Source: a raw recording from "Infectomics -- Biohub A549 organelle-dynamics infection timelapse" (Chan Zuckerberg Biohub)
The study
Live A549 human lung adenocarcinoma cells carrying fluorescent reporters were imaged in 3D over time on Mantis, a combined label-free and light-sheet microscope. With this marker, 45 fields in five wells received Zika virus at MOI 5 and 9 fields in one well were uninfected controls.

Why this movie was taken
It is one field of the collection, from Zika well B3, made to follow organelles during infection; it was not chosen for what it shows. Left panel: fluorescence, green = SEC61B (endoplasmic reticulum), magenta = pAL17 (viral infection reporter). From general knowledge, not the record, flavivirus sensors of this kind are anchored in the endoplasmic reticulum and move into the nucleus once the viral protease cuts them. Right panel: label-free phase of the same field, one plane. 57 frames, 30 min apart, 5 to 33 h after infection (first frame taken as the archive's hours post perturbation); 0.260 µm per pixel. Nine frames are empty in the archive and shown black. Fluorescence is a projection that may not span the cells' whole depth, with gamma 0.7 and fixed contrast; bright parts can saturate. Bleaching, drift and focus are uncorrected. Fields of one well can overlap.

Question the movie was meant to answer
Do the endoplasmic reticulum marker, the infection reporter and cell shape change over this period after Zika virus is added, and if so when and in which cells?

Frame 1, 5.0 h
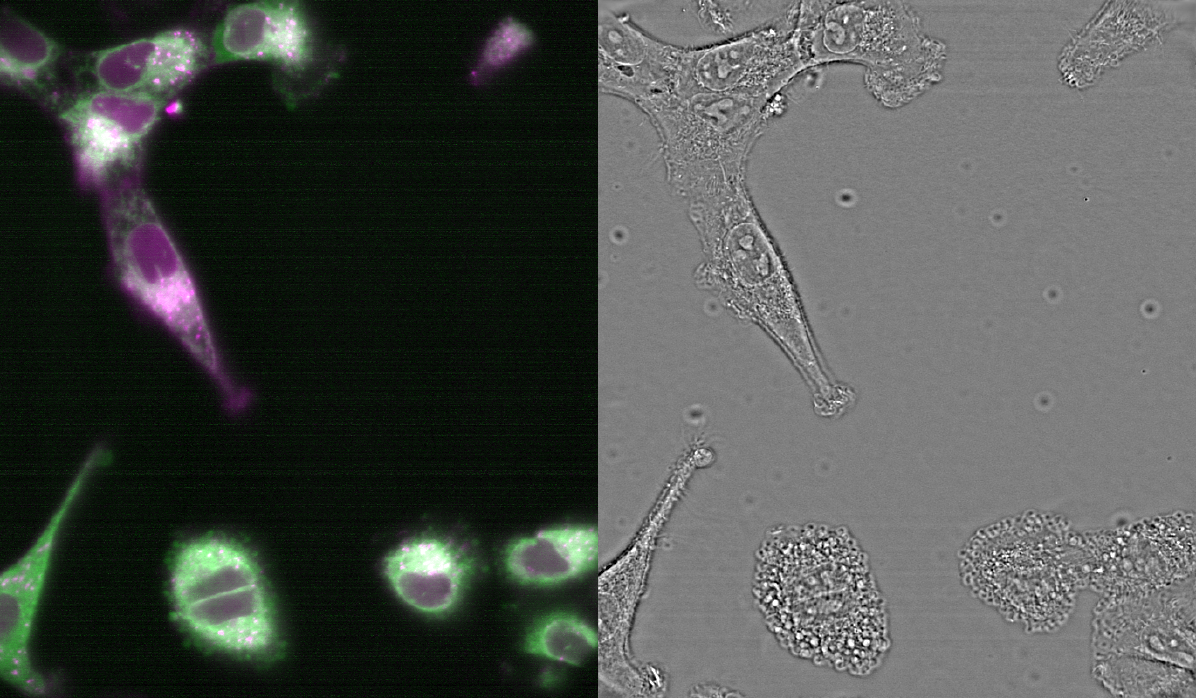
These are A549 lung carcinoma cells, whose endoplasmic reticulum (ER) normally forms the nuclear envelope, perinuclear sheets and a peripheral network where SEC61 translocons bring new proteins into the membrane. Zika virus uses the same membranes: its polyprotein is made and cut there by NS2B-NS3 and host proteases, and in other work its replication compartments are ER invaginations. The experiment asks whether SEC61B organisation, pAL17 location and cell shape shift as that takeover proceeds.

At 5 h the ER still outlines the nuclei and reaches into the processes, densest on one side of the nucleus in several cells. The upper cells are spread and linked to one another, with nucleoli clear in phase. Below, a broad cell packed with round, refractile granules has two nuclear areas divided by a SEC61B-positive line, either two apposed nuclei or one deeply folded envelope. Its granularity may be lipid droplets, vacuoles or stress, and cannot be assigned to virus from one frame.

pAL17 varies between cells. It marks juxtanuclear patches and puncta, and a diffuse pool already fills some nuclei and the long cell's tip, where SEC61B is weak. This early, that probably includes uncleaved or leaky background, so infection must be judged by change within each cell.

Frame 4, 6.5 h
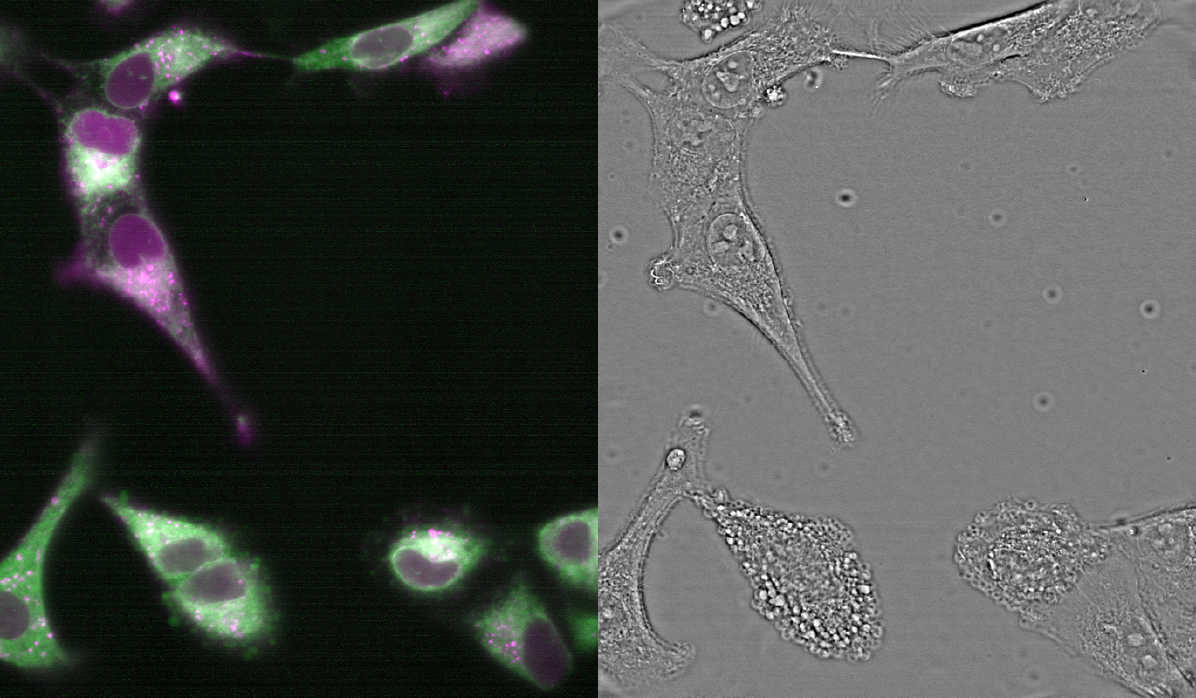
The cells are mainly migrating and remodelling their contacts, with no field-wide reporter switch yet. One upper cell leaves the cluster, stretches and meets its neighbour by 6.0 h, trailing a thin process back to the cells it left. The granular body polarises too: blebs appear on one side at 5.5 h, then merge into a SEC61B-filled protrusion that reaches the adjacent elongated cell. Its ER is evidently carried along with the advancing cytoplasm.

The granular body's two nuclear areas now round up and slide past each other, which argues against the folded single envelope I considered earlier. It is a binucleate cell or two tightly apposed cells, perhaps sisters. In the isolated cell nearby, the nucleus becomes kidney-shaped around dense juxtanuclear ER, possibly pressed by crowded organelles.

In the long cell, the pAL17 patch breaks into more distinct puncta, probably vesicular or aggregated reporter. Nuclear pAL17 looks somewhat stronger in one cluster cell, but this could reflect its changing shape or depth, so it does not yet show cleavage.

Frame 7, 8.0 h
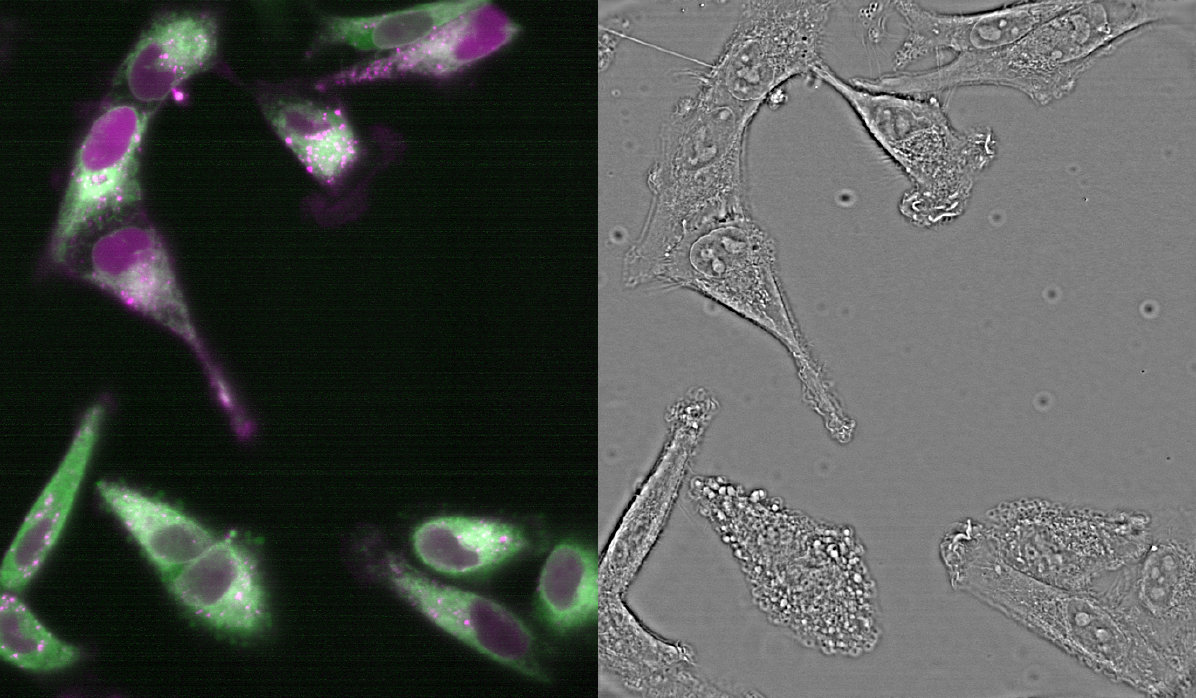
Motility still dominates, and one nucleus is becoming a candidate for reporter cleavage. The middle cluster cell's nucleus gains pAL17 steadily, about a fifth since 5 h, while the long cell's nucleus below barely changes. This strengthens the earlier hint, but the same nucleus also goes from lobed to a smooth oval as its dense ER cap spreads into a network along the elongating cell, so shape or depth could contribute.

A new cell has crawled in, probably from beyond the upper edge, led by a ruffling lamellipodium and still tethered by its tail. Its ruffles contain diffuse pAL17 but little SEC61B, so some reporter lies outside the ER without nuclear enrichment.

The kidney-shaped nucleus near the lower cells has largely relaxed to an oval as its ER cap loosens, so that deformation was reversible; another elongated cell has slid in beside it. The elongated cell next to the granular body withdrew by 7.0 h, leaving retraction fibres. Two cells lie there by 7.5 h, through either division or arrival, and one re-extends by 8.0 h. The granular body stays granular.

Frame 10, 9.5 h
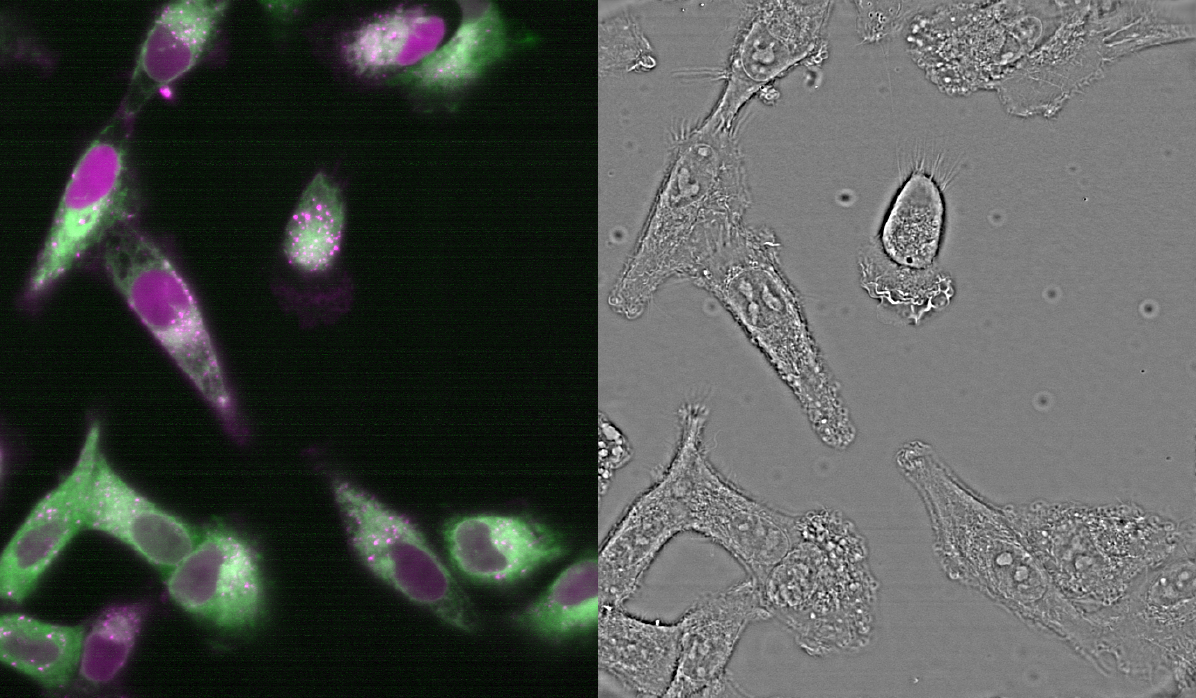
The crawling cell breaks its tether and repolarises. By 8.5 h it has lost its tail and contracted into a blebbing ball, with SEC61B packed centrally and pAL17 puncta around it. By 9.5 h a single teardrop-shaped cell pushes a ruffled lamellipodium ahead of its ER and leaves retraction fibres behind. Strong actomyosin contraction after tail release probably explains the rounding; no division is seen.

The granular body now resolves into two cells with one nucleus each, settling my earlier uncertainty. One flattens, turns smooth in phase and joins the elongated cell beside it; the other keeps some granules. Such rapid loss favours transient surface blebs over lipid droplets or lasting viral damage.

The middle cluster cell's nucleus now holds about half as much pAL17 again as at 5 h, while narrowing. The long cell's nucleus, steady until 8.5 h, rises by about 40% as its ER opens into a coarse network. Cleavage is a likely reading, because the reporter-bright area shrinks over these hours in uninfected fields, but both cells also change shape. A cell entering at the lower edge has a nucleus that stands out from its SEC61B-poor cytoplasm, yet holds no more pAL17 than the other dim nuclei.

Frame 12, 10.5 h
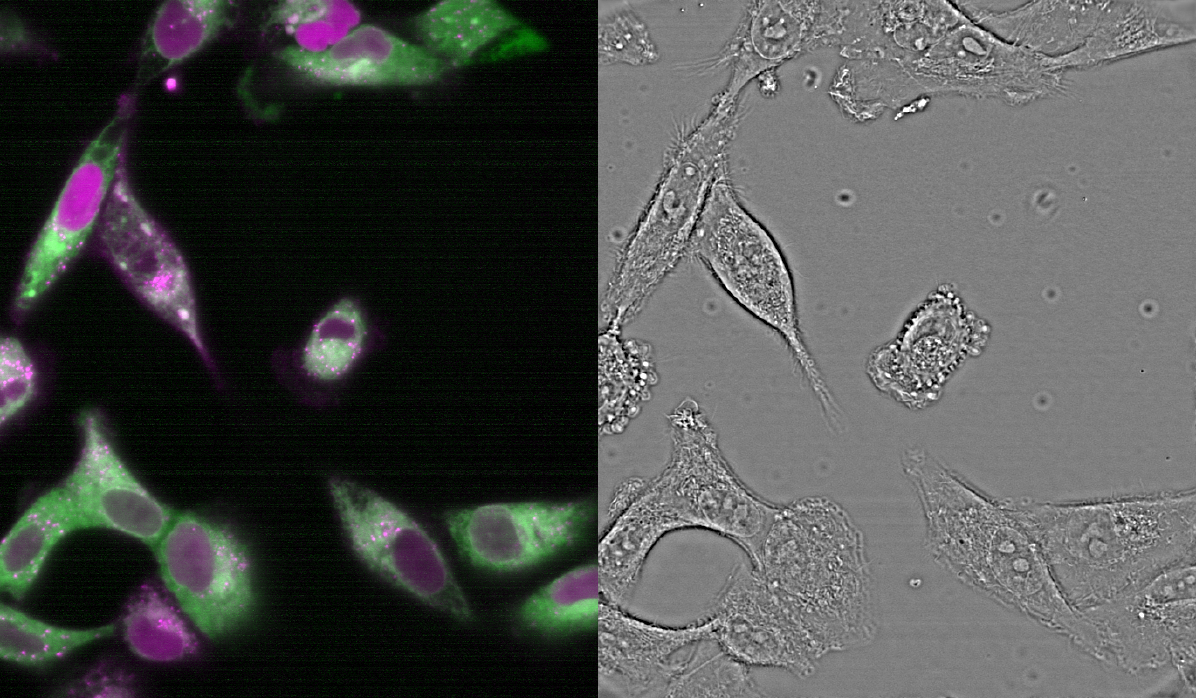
The long cell probably enters mitosis. At 10.0 h its nucleus still holds a sharply bounded pAL17 pool, but by 10.5 h that pool is gone, diffuse reporter fills the cell body and thin tail, and the cell has contracted into a thicker spindle with no clear nucleoli. Nuclear envelope breakdown would release soluble reporter this abruptly. The weak, irregular zone beside a tight pAL17 cluster may hold condensed chromosomes, though none are labelled. Envelope rupture is possible, so division or reassembly must decide. Losing nuclear signal here does not argue against earlier cleavage.

The crawling cell drops its lamellipodium, blebs all over by 10.0 h, then begins spreading again; its nucleus stays poor in pAL17. A cell entering from the side similarly swaps a ruffled front for blebs. The remaining granular cell loses its blebs and flattens into a broad lamella, again showing reversible cortical activity.

Reporter is now accumulating in more nuclei. The middle cluster cell's nucleus keeps gaining pAL17, below the display limit. Since 9.5 h the granular cell's nucleus has gained about a third and the lower-edge cell's more than half, while their neighbours stay flat. That selectivity fits protease cleavage starting in individual cells.

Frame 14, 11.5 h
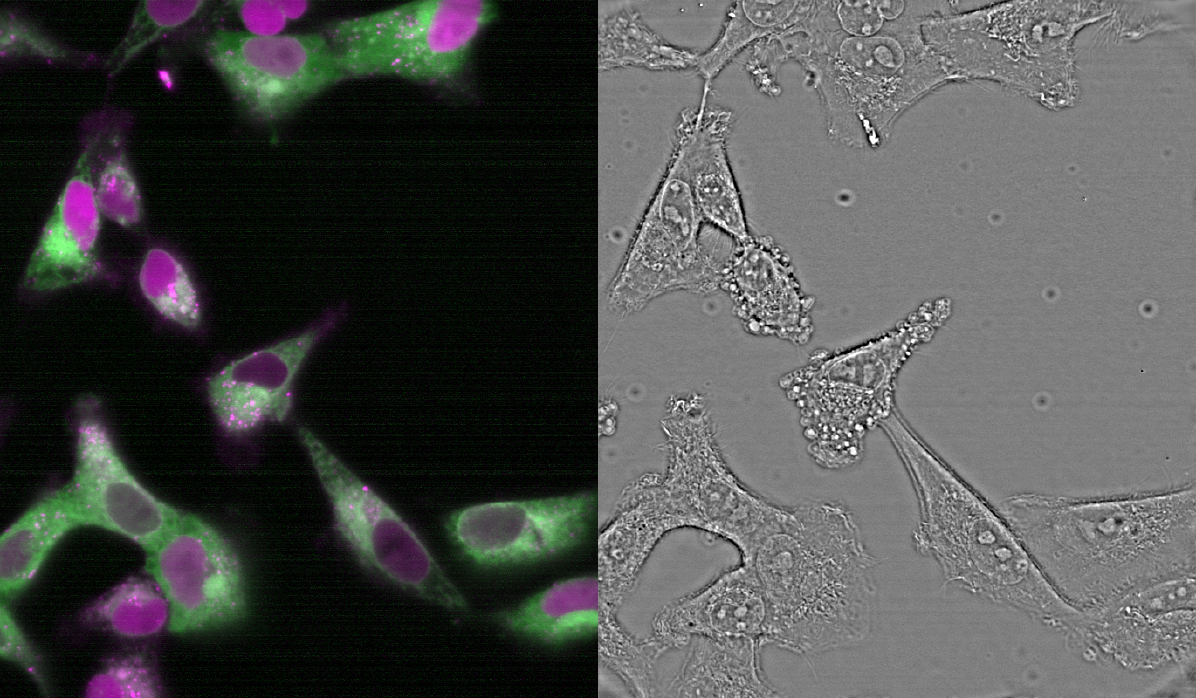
The long cell completes mitosis, confirming that its nuclear pAL17 vanished through envelope breakdown rather than accidental rupture. By 11.0 h it has become two small, round daughters with no clear nuclear reporter pool; by 11.5 h both hold SEC61B-rich cytoplasm and a pAL17-positive nucleus again. Rebuilt envelopes have probably re-imported soluble reporter already present, so this rapid return need not mean new viral cleavage. Bright puncta or clusters beside both nuclei suggest the aggregated pool was partitioned too.

The daughters exit at different paces: the upper one has flattened against its neighbour, while the lower one still blebs and has a brighter nucleus, perhaps because it is thicker or its import is further along.

The middle cluster cell withdraws its trailing process and spreads a broad base into which its ER fans out. The crawling cell elongates and meets the tip of a spindle cell, the elongated cell beside the once kidney-shaped nucleus; the crawling cell's own nucleus enlarges but stays poor in pAL17. The lower-edge cell's nucleus has about doubled its pAL17 since 9.5 h, the clearest onset so far, and another cell enters at the upper edge with strong nuclear reporter, its onset unseen.

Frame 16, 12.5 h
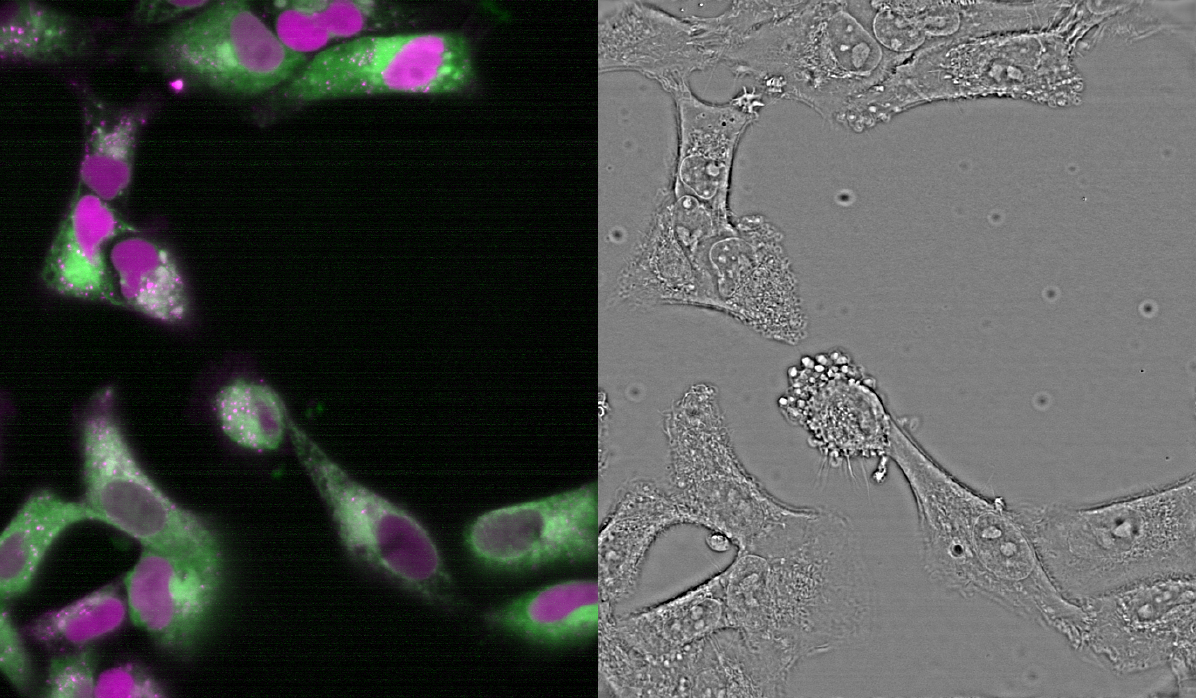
The crawling cell contracts again instead of staying elongated. By 12.0 h it is a blebbing ball with its nucleus bent into a crescent around the packed ER. By 12.5 h the nucleus is a small sliver pushed to one side, and retraction fibres mark where the cell had spread. SEC61B still bounds a reporter-poor nucleus, so this is not mitotic envelope breakdown. Cortical actomyosin contraction probably squeezes the contents together, as in its earlier, reversible rounding.

The two daughters continue their exit from mitosis. The upper one elongates toward the cells above and its nucleus fills evenly with pAL17, fitting import of inherited reporter. The lower one loses its blebs and flattens between 12.0 and 12.5 h. Its nucleus enlarges and stays lobed, and its ER forms coarse clumps also carrying pAL17. These could be post-mitotic ER remodelling or early viral reorganisation.

The formerly granular cell now pairs the two changes expected of infection: its nuclear pAL17 has about doubled since 9.5 h, and the nucleus indents around a dense ER patch. Its neighbour's nucleus and the spindle cell's are unchanged, so this is a switch in one cell rather than a field-wide drift.

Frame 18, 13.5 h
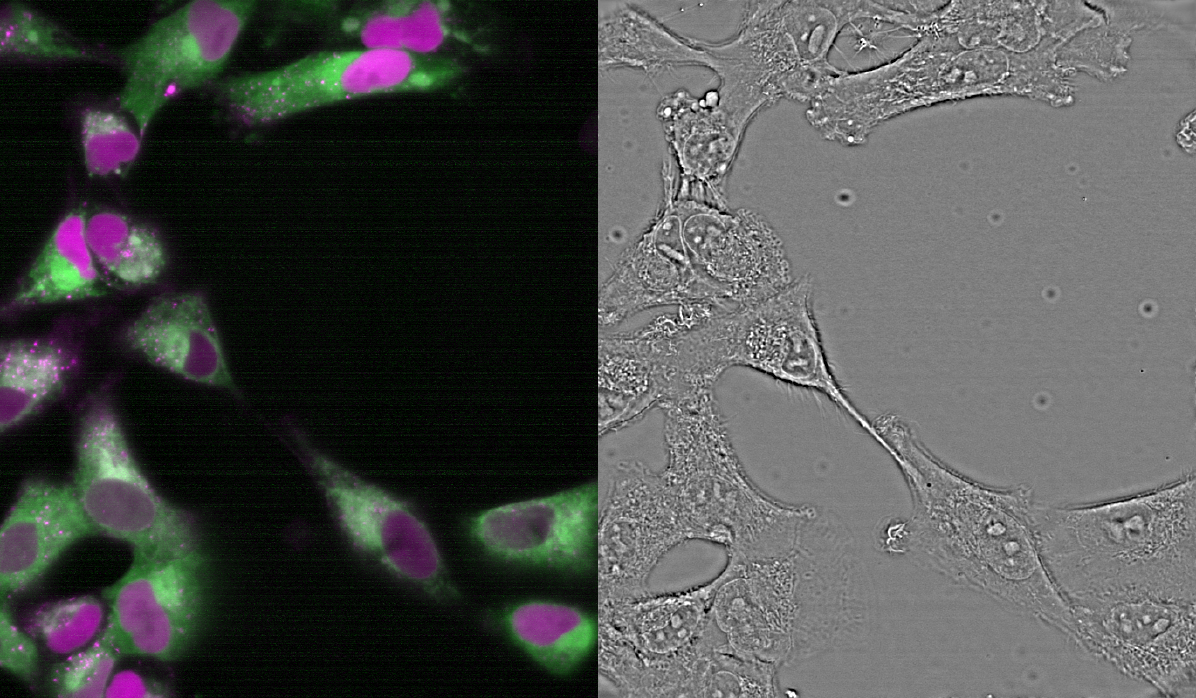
The crawling cell recovers from its contraction by respreading against the cluster, again showing that its collapse was reversible rather than cell death. At 13.0 h it is still blebbing but has shifted toward the two daughters. By 13.5 h it is a smooth polygon, its ER has opened into a looser network and its nucleus has regained a fuller outline while staying poor in pAL17. Its link to the spindle cell is now a taut strand with very little SEC61B, so cortex and adhesion probably outlast the ER there. A second blebbing cell enters at the side by 13.0 h and has flattened by 13.5 h, so this cycling is not unique to one cell.

The upper daughter shortens and pulls away from the cells below, leaving thin strands, while a neighbour's ER-containing process reaches it from above. The lower daughter's nucleus becomes rounder, but its coarse ER clumps persist, leaving slow post-mitotic recovery and viral remodelling both possible. Both daughters keep nuclear pAL17, and the granular and lower-edge cells hold the higher nuclear level they reached. The middle cluster cell's nucleus stands at about twice its 5 h level, whereas the spindle cell's is still dim.

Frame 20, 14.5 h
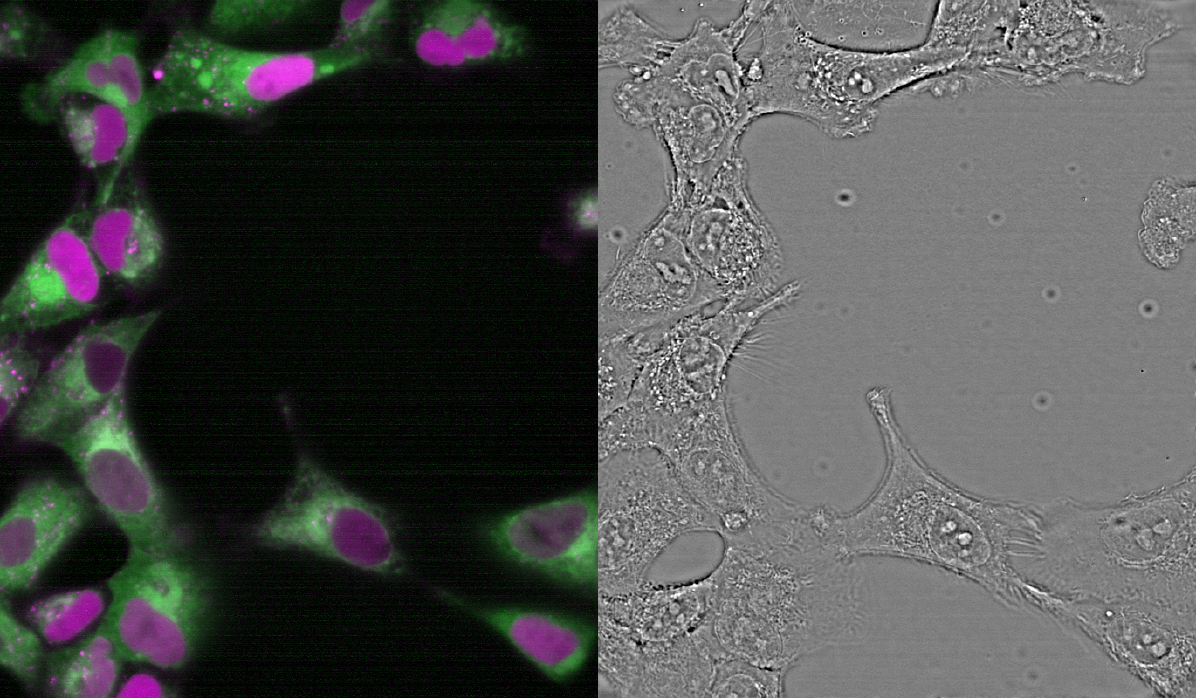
The adhesion between the crawling cell and spindle cell fails by 14.0 h, leaving hair-thin retraction fibres. Both repolarise at once: the crawling cell extends a pointed process away from its old tether and settles against the cluster, while its nucleus rounds out but stays poor in pAL17. The spindle cell first ruffles and shortens, then by 14.5 h has two arms, one reaching the lower cluster. Release of tension probably let both cells build new adhesions.

The strongly pAL17-positive upper cell broadens toward its neighbours. Its ER, mostly fine at 14.0 h, contains several rounded SEC61B-rich bodies at 14.5 h, beside pAL17 puncta. These could be ER whorls, dilated cisternae or viral membrane rearrangement; persistence will help decide whether they are more than a shape or depth change.

Another cell's ER-filled process curves around the upper daughter and reaches the lower one. The lower daughter's nucleus now indents around the clumped ER and pAL17. Two dim nuclei begin to creep up: since 12.5 h pAL17 has risen by about a third or more in the spindle cell and in the lower-cluster nucleus beside the granular cell, too little yet to call a switch.

